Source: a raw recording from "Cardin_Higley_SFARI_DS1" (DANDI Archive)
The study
MeCP2 regulates gene expression; its loss causes Rett syndrome and its excess MECP2 duplication syndrome. The collection was made to compare large-scale neocortical activity in awake, head-fixed control, MeCP2 knock-down and MeCP2 overexpression mice.

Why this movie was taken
It is one recording of many, from male mouse 102 (CRISPR MeCP2 knock-down), not chosen for its content. No stimulus is listed. Dorsal neocortex, both hemispheres from above; possibly rotated or mirrored. GCaMP brightens with pooled activity of many cells per pixel; the authors corrected for blood flow. Left: fluorescence, fixed contrast, gamma 0.7. Right: dF/F against each pixel's clip mean, -3.1% (black) to +2.4% (white), mid-grey near zero, smoothed, dim and noisy pixels damped. Midline and rear-vein changes are likely residual blood signal; mottling is noise. 200 frames, 0-59.7 s, about 0.3 s each (three 10 Hz raw frames averaged), so faster events blur. Every 4th line used, then enlarged; motion and bleaching not corrected by the clip makers; spatial scale not recorded. Wheel speed (2 s means) is mostly 20-46 cm/s, dropping to 14 at 24-26 and 34-36 s and 0 at 56-58 s; face movement is highest (41-43 of 100) at 32-40 s.

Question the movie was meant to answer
How does activity across the dorsal neocortex vary in space and time in this mouse, and does it vary with running or face movement?

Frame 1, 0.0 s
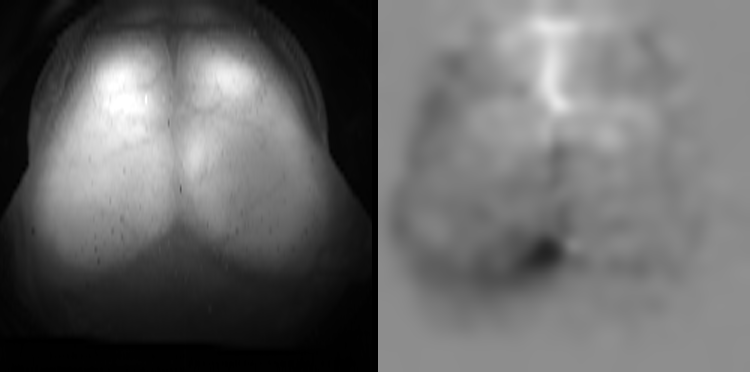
The two hemispheres of dorsal neocortex sit side by side here, with the narrower frontal end probably at the top and visual and retrosplenial cortex toward the broad rear end. When neurons fire, calcium enters through voltage-gated channels and GCaMP brightens, so each pixel pools the spiking and dendritic and axonal calcium of many cells. In other mice, running and facial movement go with arousal, when noradrenaline and acetylcholine shift cortex into a more active state, and callosal and thalamic connections keep the two sides largely matched. MeCP2 binds methylated DNA and tunes neuronal gene expression, so its knock-down could alter this coordination, though one mouse without a control cannot show that.

The mouse is running as the clip opens, yet most cortex sits near its own clip mean, as expected if running is its usual state in this minute. A weak rise spans central and medial cortex on both sides, while posterior and lateral cortex on one side is slightly below average. The strongest changes, a bright anterior midline and a dark patch at the rear midline, follow the sagittal sinus and its junction with the transverse sinus, so they probably report blood volume rather than firing. The brighter frontal patches in raw fluorescence may reflect expression or illumination, not activity.

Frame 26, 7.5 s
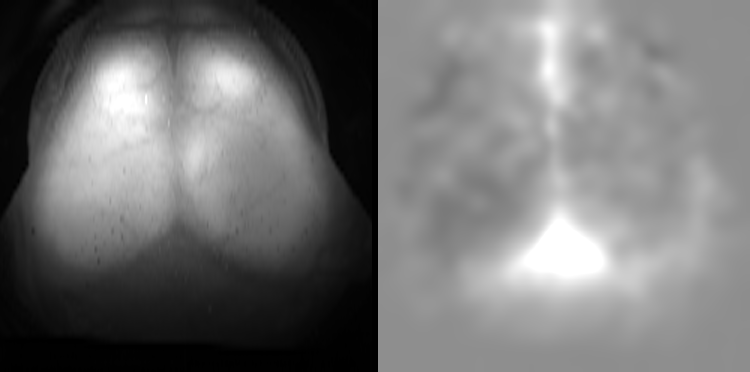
Cortical activity swings up and down together on both sides while the mouse keeps running. Both hemispheres dip about 0.7% below their mean at 0.6 s, frontal and central cortex rises slightly above it near 2.4 s and again at 3.6-3.9 s, and most cortex dips at 5.1 s and at 6.9 s before returning to about average by 7.5 s. Shared dips lasting about a second or less suggest a common drive, probably neuromodulatory or thalamic input plus callosal coupling, though imperfect blood correction could also produce them. The listed wheel speeds include no pause here, so stopping does not explain the dips.

The largest change is probably vascular. The rear midline, darkest at 0.6 s, moves in jumps, nearing its mean at 2.1 s, darkening again at 3.0 s, and becoming strongly bright from about 4.5 s, spreading to both sides from the sinus junction while nearby cortex does not follow. Draining veins changing in blood volume, and so in light absorption, would fit the overall reversal, though the jumps are fast for slow filling. The earlier one-sided posterior deficit was probably partly transverse-sinus signal, since it sharpened into a band along the rear margin, then faded.

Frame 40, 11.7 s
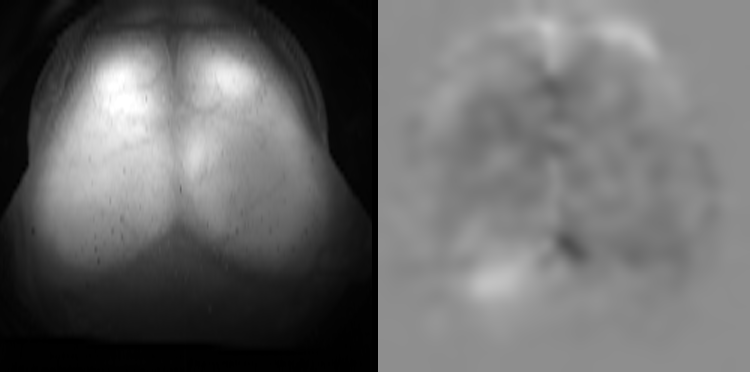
Both hemispheres slip back below their mean while the mouse keeps running, repeating the earlier shared dips. Activity is near or just above average until 8.1 s, then falls widely by 8.7 s, and by 9.0-9.3 s is lower in the lateral cortex of one hemisphere. It partly recovers, falls again on both sides at 9.9-10.2 s, returns to about its mean at 10.8 s, and is slightly low again at 11.7 s. Recurrence on both sides without a listed pause fits a fluctuating shared input, probably thalamic or neuromodulatory, better than a locomotion switch, though residual blood signal remains possible. Paired central patches that lag behind near 11.1 s, lower in one hemisphere, are too weak and brief to assign to a cortical area.

The rear sinus signal shrinks at 10.2 s, rebounds, then collapses from strongly bright to slightly dark between 11.4 and 11.7 s. Slow venous filling alone, my earlier explanation, does not easily account for a reversal within 0.3 s; a venous pressure change, perhaps driven by body movement, fits better. A bright rim appears along one frontal margin at 11.7 s, but the brain image shows no measurable sideways or fore-aft shift, so its cause is unclear.

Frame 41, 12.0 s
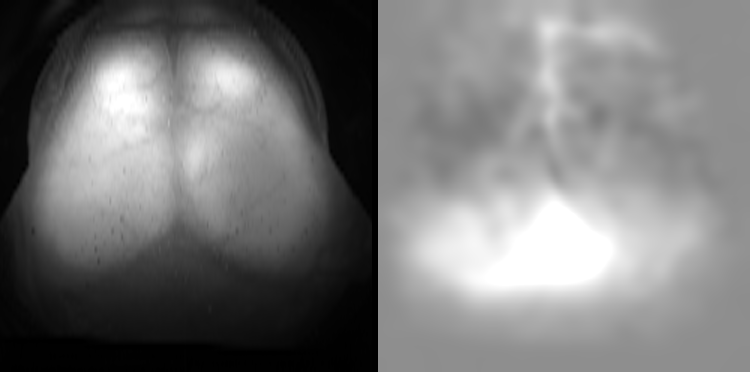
Posterior cortex brightens on both sides within about 0.3 s while frontal and central cortex stays near its mean, so this is not a recovery of the shared dip. Posterior cortex reaches about 1.7% above its mean in one hemisphere and 1.2% in the other, and the medial posterior strips, probably retrosplenial, about 1%. The rear wedge over the sinus junction is saturated bright in the same frame and the sagittal sinus brightens farther forward, leaving a thin darker stretch just ahead of the wedge.

The wedge's jump is probably venous, perhaps from a pressure change tied to a body movement. It does not readily explain the cortical rise, because an equally saturated wedge at 11.4 s, with the same glow behind the brain, left posterior cortex within about 0.5% of its mean. Synchronized firing of visual and retrosplenial neurons is therefore probable, although blood signal in posterior cortex itself could add to it. The brain image shows no measurable in-plane shift. The listed wheel speeds include no stop here.

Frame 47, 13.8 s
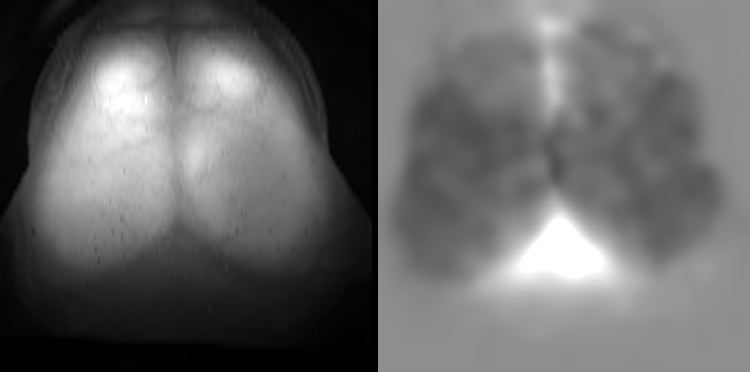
Both hemispheres enter another shared dip while the mouse keeps running. Cortical activity climbs to slightly above its mean by 12.9 s, begins slipping at 13.2 s, then falls together on both sides by 13.8 s, most in lateral and central cortex, about 1%, and about half as much in frontal cortex. A drop over about 0.6 s is compatible with firing easing off while cells clear calcium and GCaMP dims. With the earlier dips, this again fits a fluctuating common drive, probably thalamic or neuromodulatory, though irregularly spaced dips do not establish a rhythm and residual blood signal remains possible.

The sinus signal follows its own course: the anterior midline peaks at 12.6-12.9 s, and the rear wedge shrinks by 13.2 s, then regrows as cortex darkens. The posterior cortical rise fades by 12.9 s while the wedge stays bright, so the two are separable, which strengthens the case for a visual or retrosplenial contribution at 12.0 s.

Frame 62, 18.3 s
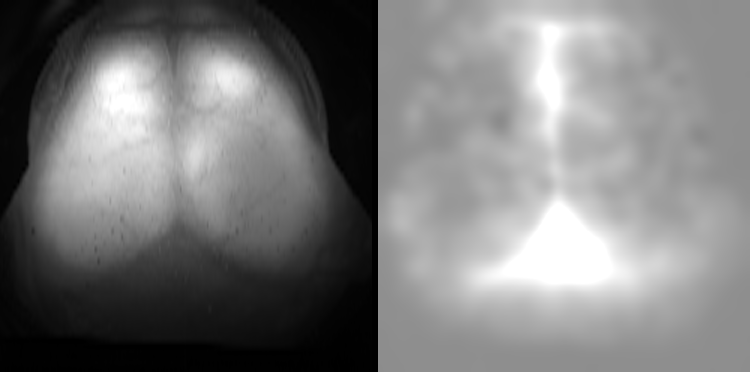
Both hemispheres climb out of the dip, fall briefly into a shallower one, then rise above their mean, all while the mouse keeps running. Cortical activity recovers partway by 14.4 s and is close to average by 16.2 s, when lateral cortex of one hemisphere is slightly higher. It falls on both sides from 16.8 s, is lowest at 17.1 s and has partly recovered by 17.4 s. Another brief, largely bilateral dip without a listed pause fits a fluctuating shared input acting within running, though not a regular rhythm.

The rise at 18.3 s is harder to credit to neurons. It is strongest in medial posterior cortex, probably retrosplenial, at about 1%, and weakest in lateral cortex, and it arrives as the sagittal sinus brightens along its length and the rear wedge, slightly dark at 17.7 s, becomes saturated again. Residual blood signal beside the veins therefore probably contributes. Yet at 13.8 and 16.8 s cortex was low while the wedge was bright, so sinus signal alone does not explain the dips.

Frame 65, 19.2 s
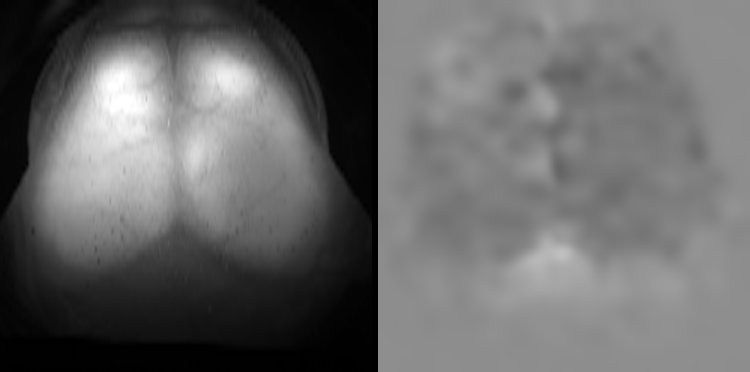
Both hemispheres drop into another shared dip while the mouse keeps running. Cortical activity stays slightly above its mean at 18.6 s, settles near it by 18.9 s, and falls below it by 19.2 s. The dip is fairly even across one hemisphere; on the other, frontal cortex stays closer to average. Less synchronized firing after a shared thalamic or neuromodulatory input eases could produce this, with the fall smoothed by calcium clearance and GCaMP's own decay. The listed wheel speeds again include no pause.

The sinus signal falls first: the anterior midline and rear wedge weaken by 18.6 s, before cortex does, and the wedge is only faint at 19.2 s. Unlike at 13.8 and 16.8 s, vessels and cortex now decline together, so some of this dip may be blood signal. Light and dark flanks along the midline at 19.2 s are compatible with a very slight sideways brain displacement, although none is visible in raw fluorescence.

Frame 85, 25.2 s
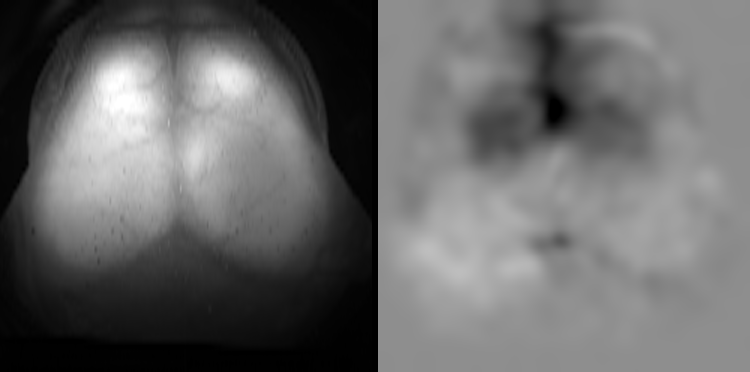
Paired central regions of both hemispheres lose activity as the mouse slows, in the clearest match with behaviour so far. These patches are probably limb sensorimotor cortex. Frontal and central cortex is already slightly low at 23.1 s, when listed speed has dropped from 41 to 22 cm/s, and the patches fall to about 2.7% below their mean at 24.6-24.9 s, in the 14 cm/s bin. Weaker limb motor and sensory drive is a plausible cause, though 2 s means cannot show which came first; in other mice, limb motor cortex depolarizes as running speed rises (PMC5883328). Posterior and lateral cortex briefly rises at 23.4 s, but it too falls about 1% below its mean at the trough, so the slowing quiets the whole dorsal surface, most in the central patches. The anterior midline turns black with them, so venous change may deepen the drop. By 25.2 s the patches are halfway back and posterior cortex is modestly above its mean.

Earlier, cortex on both sides rises from the dip at 19.2-19.5 s to above its mean at 20.1 s. At 21.3 s activity concentrates in paired posterior patches, probably visual cortex, while the rear midline is dark, which favours neurons over sinus spread. They strengthen in one hemisphere at 21.6 s and fade by 22.5 s.

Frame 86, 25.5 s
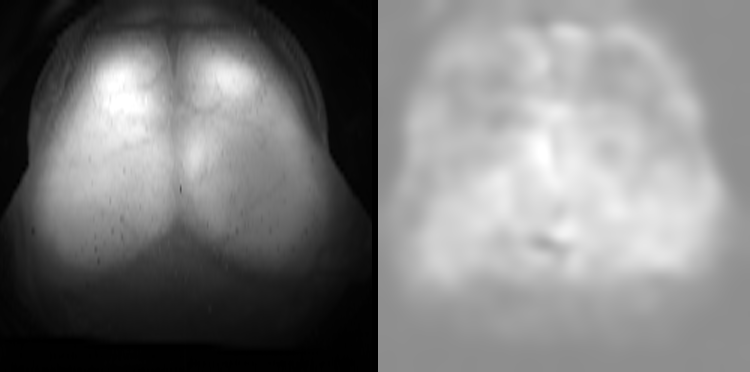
Both hemispheres rebound together, completing within about 0.6 s the fastest cortex-wide rise so far. From the trough at 24.9 s, where all cortex lay below its mean, activity reaches 1.4-1.8% above it in posterior and medial cortex, probably visual and retrosplenial areas. The paired central regions gain most, climbing from about 2.7% below their mean to about 1.2% above it, yet end slightly less active than posterior cortex, as do lateral and frontal cortex. Such a rapid bilateral rise fits synchronized firing under a shared thalamic or neuromodulatory drive, since calcium entry brightens GCaMP quickly, whereas activity-driven blood flow usually takes about a second to build.

It falls late in the 24-26 s slow-running bin, so it could accompany renewed acceleration or a postural adjustment, but 2 s means cannot show this. The anterior midline flips from black to bright in the same step, and a rim persists along one frontal margin, so a venous pressure change may add to the rise; raw fluorescence shows no displacement.

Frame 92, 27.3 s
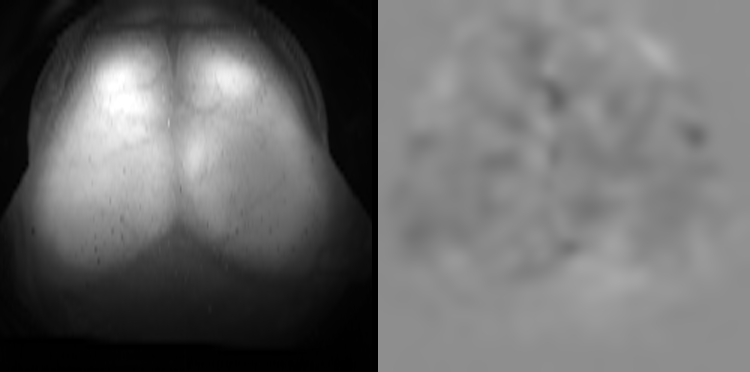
The shared surge ends from front to back, within about two seconds, even though the listed wheel speed is back at 36 cm/s. Frontal cortex falls to near its mean by 25.8 s while posterior cortex stays active. Most cortex is close to average by 26.4 s, and both hemispheres are slightly below it by 27.3 s. The surge was therefore a brief event, not a state sustained by faster running. Probably a short thalamic or neuromodulatory input eased, with visual and retrosplenial areas staying active longest.

The rear wedge becomes intensely bright only at 25.8 s, after posterior cortex had already risen, then fades by 26.4 s. That order favours neurons for the initial rise, but the wedge may inflate the posterior signal at 25.8 s. From 26.4 to 27.0 s posterior cortex is higher in one hemisphere, probably visual cortex, without a bright wedge. The brain image shows no measurable shift, so this brief asymmetry is probably at least partly neural.

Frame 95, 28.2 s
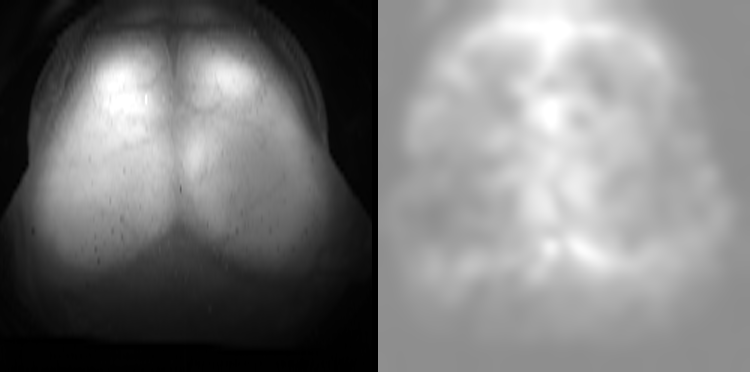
Both hemispheres climb out of the low phase within about 0.9 s, and the rise ends up concentrated along the medial cortex. Activity is near its mean by 27.6 s and modestly above it by 27.9 s. By 28.2 s, paired strips beside the posterior midline, probably retrosplenial cortex, are clearly raised, while posterolateral cortex on both sides stays closer to average. A slightly darker line separates the strips, so they are not simply one glow from the sagittal sinus. Medial neurons driven by shared thalamic or callosal input could produce this. The listed wheel speeds include no pause, so another surge arises within ongoing running.

The order reverses that at 25.5 s: the rear wedge brightens first, at 27.6 s, then extends along the posterior margins before medial cortex peaks. The anterior midline and both frontal rims also become bright by 28.2 s. Venous change or brain movement therefore probably contributes more here, and this surge is weaker evidence for synchronized firing.

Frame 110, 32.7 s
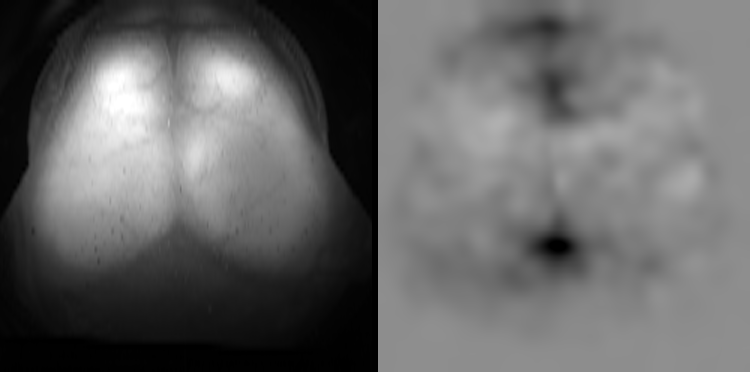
Central cortex takes over as the medial surge fades, and stays active for about two seconds as the mouse reaches its fastest running of this stretch. The strips that were probably retrosplenial return toward their mean by 28.8-29.1 s, so that surge was brief, like the one at 25.5 s. Central cortex, probably limb sensorimotor, then rises on both sides, peaking about 1.5% above its mean at 29.7 s, with frontal cortex and a lateral patch in one hemisphere. The rise first grades into an intensely bright anterior midline, but central cortex remains raised at 30.3-30.6 s, more in one hemisphere, after that midline signal has faded, and again in both at 31.8 s. Listed speed climbs to 38 and then 44 cm/s here, so stronger limb motor and sensory drive may contribute.

The rear wedge is dark at 29.4-29.7 s, when the retrosplenial strips are not below their mean, then intensely bright at 31.2 s, when most cortex rises only slightly, so these swings are mainly not neural. By 32.7 s both ends of the midline are dark, posterior cortex is slightly low, and central cortex stays near its mean. The 32-40 s period of high face movement thus opens without a cortex-wide rise.

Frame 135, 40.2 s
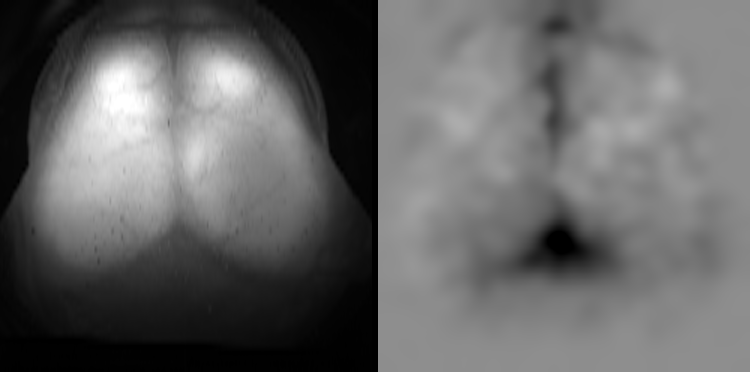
Posterior and lateral cortex becomes active around the mouse's second slowing, while frontal cortex falls. The rise starts one-sidedly at 33.3 s in posterior and lateral cortex of one hemisphere and is still stronger there at 33.9 s. By 35.1 s it lies in paired lateral patches and is stronger posteriorly in the other hemisphere, with the rear wedge no longer bright. That persistence favours neurons, perhaps visual and lateral somatosensory, though the wedge may inflate the 33.9 s frame. The rise appears before the 34-36 s slow bin, so slowing need not have caused it. Distinct central troughs like those at 24.6 s are not evident, although frontal cortex and the anterior midline both drop at 35.1 s, which weakens my link between slowing and limb-cortex loss.

The swings continue within the period of high face movement: both hemispheres dip about 0.8% below their mean at 37.2 s and again at 38.7 s, then rise about 0.7% above it at 39.3 s, and are near it by 40.2 s. So high face movement brings no sustained cortex-wide rise. The anterior midline turns intensely dark at 35.1 s, bright at 36.6 s and dark again at both dips; a bright band follows one posterior margin at 39.0 s. These probably reflect venous change, which may deepen the dips.

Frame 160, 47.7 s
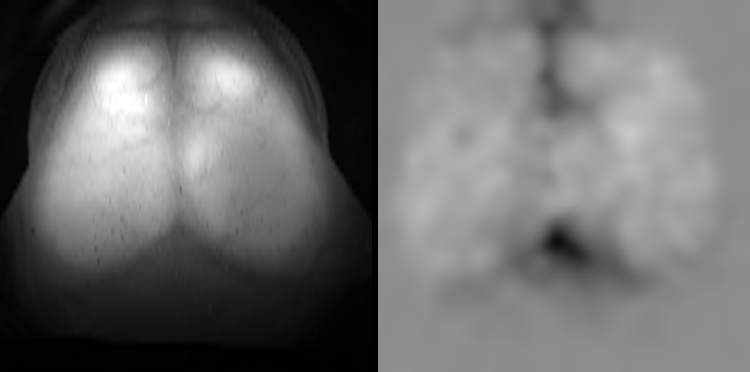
Frontal and central cortex on both sides becomes active in bursts while the mouse keeps running, and the activity only later reaches most of the dorsal surface. Cortex is slightly low at 41.1 s, rises briefly on both sides at 42.0 s, and dips again at 43.2 s. By 43.8 s frontal and central neurons are more active, reaching about 1% above their mean at 44.1-44.4 s; they fall back at 45.0 s, rise again at 45.3-45.9 s, and most cortex is then near its mean until 47.4 s. By 47.7 s a modest rise includes posterior and lateral cortex while both ends of the midline remain dark, which favours shared thalamic or neuromodulatory drive over sinus spread. The bursts follow the period of highest face movement, but they coincide with listed speed climbing from 26 to 40 cm/s, so limb motor and sensory drive may contribute to the frontal-central rise.

The rear sinus stays dark for most of this interval, deepest around 43.8-46.5 s, with brief relief at 42.0 and 47.1-47.4 s. Such a prolonged change fits increased venous blood volume better than a brief jerk. Its retreat may exaggerate the late posterior rise, and the bright anterior midline at 44.1-45.6 s may inflate the frontal signal then.

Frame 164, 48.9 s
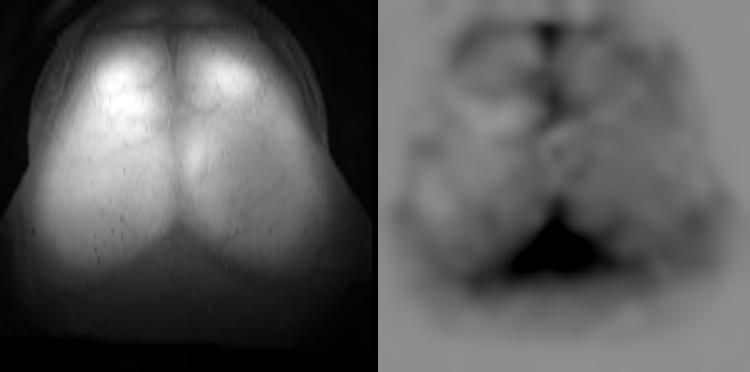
The active phase peaks across both hemispheres at 48.0 s, then gives way to low signal within about a second while the mouse keeps running at about 40 cm/s. At the peak, frontal, central, posterior and medial cortex are all raised while the rear sinus is close to its mean, so synchronized firing under a shared thalamic or neuromodulatory drive remains the best explanation for the rise. Activity has halved by 48.3 s.

The collapse at 48.6 s is less clearly neural. Frontal cortex and most of one hemisphere fall below their mean just as the anterior midline and rear wedge turn black, and darkening reaches behind the cortex, where cortical firing cannot be the source. A venous pressure change probably adds to any real loss of firing. Central cortex of the other hemisphere holds near its mean, with a small patch still slightly raised, and by 48.9 s only a medial patch stands out, so the fall is uneven. A collapse during fast running shows that speed alone does not hold cortex active. The wedge's near-disappearance and return within 0.9 s weakens slow venous filling as its explanation.

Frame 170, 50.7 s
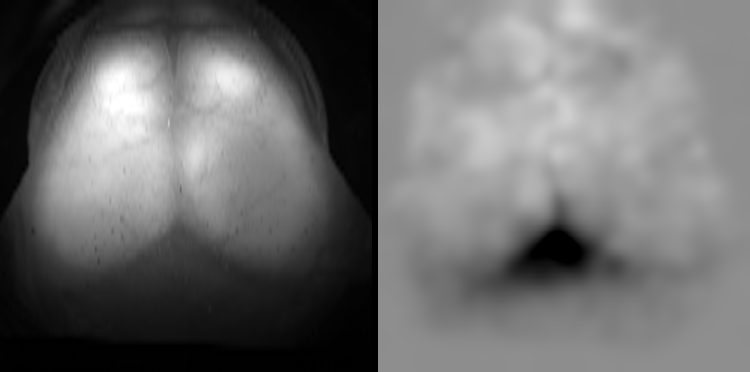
Both hemispheres recover from the collapse within about two seconds, with no listed pause in running, and frontal and central cortex leads. Cortex is still low at 49.2 s, apart from a central patch in one hemisphere, and remains below its mean at 49.5 s. Central and lateral cortex is near its mean by 49.8 s, slightly raised laterally in the other hemisphere, while medial frontal cortex lags until 50.4 s. By 50.7 s frontal, central and medial neurons are raised on both sides, central cortex by almost 1%, but posterior cortex is only at its mean. The low phase thus looks like a brief interruption of frontal-central activity. A returning shared thalamic or neuromodulatory drive could re-engage these areas.

The rear wedge stays black throughout, so cortex recovers independently of the rear sinus. That makes a real loss of firing at 48.6 s somewhat more plausible than I allowed, although the wedge probably still depresses the posterior margins. The anterior midline turns from dark at 50.1 s to bright at 50.7 s, and brightening reaches ahead of frontal cortex, so venous change may inflate the frontal rise.

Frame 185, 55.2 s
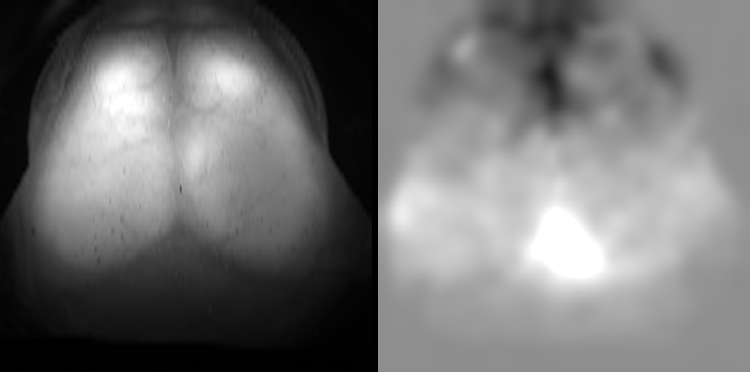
Both hemispheres leave a broad active state, then posterior and lateral cortex brightens abruptly just before the mouse stops. Activity spreads to posterior cortex and stays high at 51.0-51.6 s, with the rear wedge nearly gone, so sinus signal did not create that phase. It drops to about the mean within 0.3 s, by 51.9 s, as the wedge turns black, leaving modestly raised paired central patches, probably limb sensorimotor cortex, at 52.8 s. Cortex dips on both sides at 53.7 s, more in one hemisphere, as the midline and posterior margins darken, and is near its mean again by 54.6 s.

By 55.2 s posterior and medial cortex is about 1.2% above its mean and the wedge is saturated bright, while frontal cortex and the anterior midline are dark. Listed speed has already halved, from 39 to 19 cm/s, so the change may accompany braking, with venous pressure shifting as the mouse braces. Equally saturated wedges at 11.4 and 15.3 s left posterior cortex near its mean, so this rise probably includes visual or somatosensory firing. A bright patch on one frontal margin and a dark one on the other could mark slight brain displacement. Posterior activity with frontal loss resembles 33.9 s, also near a slowing.

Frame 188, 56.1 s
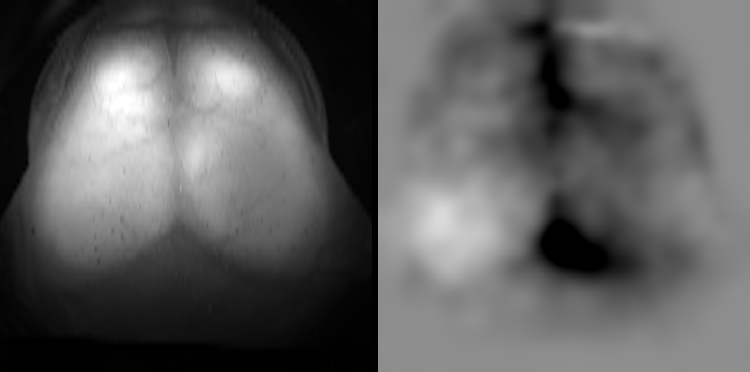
Posterior cortex of one hemisphere, probably visual cortex, becomes the most active region just as the mouse stops, while the matching area on the other side rises only modestly. The rise strengthens to about 2.2% at 55.5 s as the rear wedge collapses from saturated bright to slightly dark, stays high at 55.8 s, and survives as a smaller patch at 56.1 s with the wedge black. Sinus spread cannot explain that persistence, so a neural contribution is probable. One-sided visual input or weaker callosal matching could produce the asymmetry; because the opposite hemisphere led at 33.3-33.9 s, it is not a fixed bias of one side. Brain tilt remains possible, since a bright rim flares along the opposite frontal margin at 55.8 s, though no in-plane shift is measurable.

By 56.1 s most other cortex falls below its mean as the whole midline blackens, resembling the collapse at 48.6 s but larger. The listed wheel speed is zero from 56 s, so reduced motor and arousal drive may contribute, but a venous or mechanical effect of stopping probably deepens the fall.

